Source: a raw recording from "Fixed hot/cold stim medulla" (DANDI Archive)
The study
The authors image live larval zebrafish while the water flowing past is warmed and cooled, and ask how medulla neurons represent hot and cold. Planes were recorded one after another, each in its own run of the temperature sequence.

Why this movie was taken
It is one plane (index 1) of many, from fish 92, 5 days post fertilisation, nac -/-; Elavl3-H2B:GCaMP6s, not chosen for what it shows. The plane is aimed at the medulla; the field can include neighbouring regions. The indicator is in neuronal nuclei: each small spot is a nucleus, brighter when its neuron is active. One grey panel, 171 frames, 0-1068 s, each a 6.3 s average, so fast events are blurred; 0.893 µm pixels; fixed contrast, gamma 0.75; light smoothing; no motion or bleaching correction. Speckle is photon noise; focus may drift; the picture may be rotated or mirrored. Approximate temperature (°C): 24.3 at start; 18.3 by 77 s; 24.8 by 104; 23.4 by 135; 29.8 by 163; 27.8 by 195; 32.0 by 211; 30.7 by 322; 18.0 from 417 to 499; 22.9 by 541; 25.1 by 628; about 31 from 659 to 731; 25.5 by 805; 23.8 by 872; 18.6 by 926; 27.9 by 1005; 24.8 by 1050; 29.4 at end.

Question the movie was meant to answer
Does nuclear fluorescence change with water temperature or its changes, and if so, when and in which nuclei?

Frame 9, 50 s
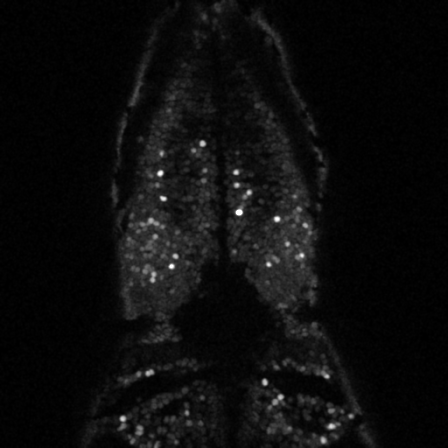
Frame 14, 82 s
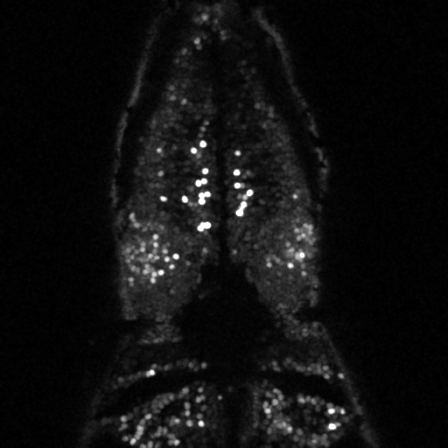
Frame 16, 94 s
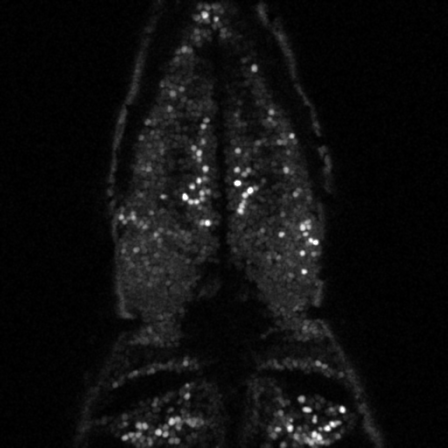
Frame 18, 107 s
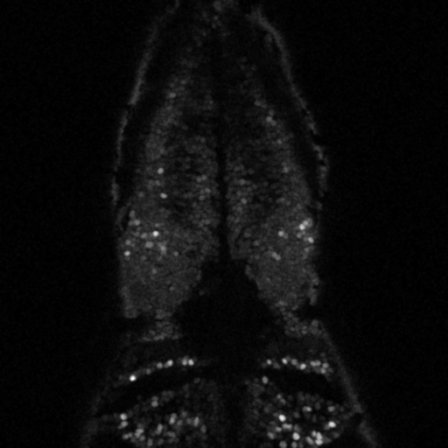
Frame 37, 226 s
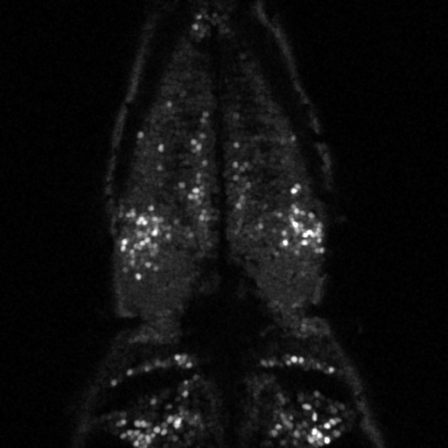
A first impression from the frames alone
The same midline neurons are tonic in cold and burst in heat. Seen: the columns stay intense through both holds near 18 °C (417-499 s and 926-972 s) and at the first trough. Near 31 °C they fire in short episodes shared by both sides (e.g. 214, 270, 302, 697 s), and they are dark near neutral temperature (547, 836 s). After allowing for a small tissue offset, the spacing of several nuclei at 697 s closely resembles the cold pattern at 427 and 917 s, so the hot and cold sets probably overlap strongly. Inference: these may be reticulospinal or other premotor/arousal neurons that read distance from preferred temperature, with firing mode rather than cell identity separating cold from heat. Continuous firing and closely spaced bouts cannot be told apart with nuclear calcium averaged over 6.3 s.

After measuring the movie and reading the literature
Same brainstem cells: sustained in cold, bursts in heat
In a young zebrafish, two rows of nerve cells beside the hindbrain midline stay bright in cold water, are almost silent at middling temperatures, and in hot water many of the same cells flash briefly, mostly on both sides at once; whether they drive swimming was not tested.

What cannot be tested comes first: these files hold no tail or nerve record, paralysis or cell marker. Motor identity, cause, and tonic firing as opposed to very rapid bouts are open.

What is seen is a shared set of midline nuclei. In this plane, 21 of 37 responding medial nuclei are active in both cold holds and both heat holds; 12 are cold-only and 4 heat-only. In the lateral cluster of the same frames only 6 of 55 are shared. Spots found independently in cold and heat images coincide at 26 positions, against at most 7 for shifted maps.

The time courses differ. All 24 shared nuclei studied drop by at least 39% in a single frame in each heat hold; none does in the second cold hold. The first cold hold is less clean: 9 of 24 show such drops and 18 fall below half their maximum, during a focus shift that may or may not explain it. In heat the two sides rise together (r 0.76 and 0.80), though pairs of single cells correlate at only 0.40.

Could processing have made this? Display clipping hides modulation in cold, but less-clipped halos agree. The 6.3 s averaging makes tonic firing and a burst in every frame indistinguishable; bursts every 12.6 s should be visible if decay matches that measured on leaving cold. Drift and focus alter which extra nuclei appear, but burst size is unrelated to frame shift or sharpness.

Evidence against the first reader's code of 'distance from preferred temperature': 17 of 27 shared nuclei fire near 24 °C at 590-603 s, others burst near 25.5-26 °C, 3 of 24 are active through most of the first heat hold, and onset temperature varies between cooling ramps. Episodic bilateral drive, commoner in heat, plus separate sustained cold drive fits better.

Repetition is limited. Plane 2 of the same fish repeats it by position (34 coincidences, null maximum 11), though the activity table there is not significant. Plane 3 and a second fish give few shared nuclei; deep plane 16 shows overlap without clear bursts; a deep plane of a third fish shows none.

The record reports no results and the study's paper was not found. The nearest opened paper, PMC6134141, shows a medial hindbrain stripe locked to swimming. What remains new is that the same nuclei are sustained in cold and burst in heat, firm in one fish. Recording motor output during the cold hold would decide the rest.

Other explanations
1. Cold signal is a run of closely spaced swims or struggles, the cells being motor in both conditions: about 25%. For: a medial hindbrain stripe is known to be swim-locked. Against: nothing decisive. Frame shift is smaller in cold (0.14 px) than in heat (0.32 px), but this proxy was never shown to detect tail movement.

2. Direct effect of cold on calcium extrusion or excitability: about 15%. For: cold signal very bright. Against: only a subset of nuclei, reversible within about 20 s, three times, starting at 20-25 °C.

3. Slow indicator in cold merging heat-like bursts: about 5% for hold 2; not excluded for bursts every frame, and weaker as an exclusion if decay at 18 °C is slower than measured while warming.

4. Movement, focus, or light spread between neighbours: under 5% for the shared core. Static-structure correlation is similar at heat peaks (0.81-0.92) and troughs (0.74-0.91); burst size is unrelated to frame shift (rho 0.09) or edge sharpness (rho 0.05); separately detected hot and cold peaks coincide. Focus change does add and remove nuclei at 412-460 s and 986-1000 s and may inflate the cold-only count.

5. Different cold and heat cells: rejected for 21 of 37, still true of up to 16 of 37.

6. Eye-position or gill-ventilation neurons: untested; left-right synchrony argues against eye position.

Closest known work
Nearest opened: PMC6134141 (passages): medial-most glycinergic, engrailed1b hindbrain stripe tightly locked to swim bouts, during visual motion at 22-26 °C. Same: medial stripe, episodic. Left as new: the same cells sustained in cold and bursting in heat. That new cells belong to this stripe is untested.
PMC10545542 (passages): medial medullary V2a neurons encode forward swimming. Same: medial, episodic. Differs: no thermal test in the passages read.
PMC8996001 (passages): cooling to 11 °C gives a widespread calcium surge in hindbrain and pretectum. Same: cold raises hindbrain calcium. Differs: broad, deep cold, no heat comparison.
PMC7618495 (opened): reticulospinal command modules; no match for thermal, temperature or heat.
PMC13719168 (passages): anatomy of spinal-projecting neurons only.
PMC5025543 (passages): heat and cold as behavioural stressors; no imaging seen.
PMC12393609 (passages): motor-associated hindbrain activity, no thermal series seen.
Not opened: Haesemeyer 2018 (Neuron, heat-evoked swimming), cited in PMC6134141; the most important unread lead.

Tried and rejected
First spot detection missed bright nuclei and was replaced. Restricting to unclipped shared nuclei left none, so halos were used. Frame shift and edge sharpness gave no relation to bursts but lack a positive control for tail movement. Burst timing between runs is inconclusive in the second heat hold (planes 2 and 3 zero-lag r 0.61, shift maximum 0.68). Left-right correlations in cold are dominated by slow change and clipping; in plane 3 they are negative (-0.43, -0.92) and in fish 85 -0.74 and 0.04, so no claim of cold synchrony is made. The activity-table test failed in planes 2 and 3 while the position test passed in both, marginally in plane 3. A check failed on a software argument.

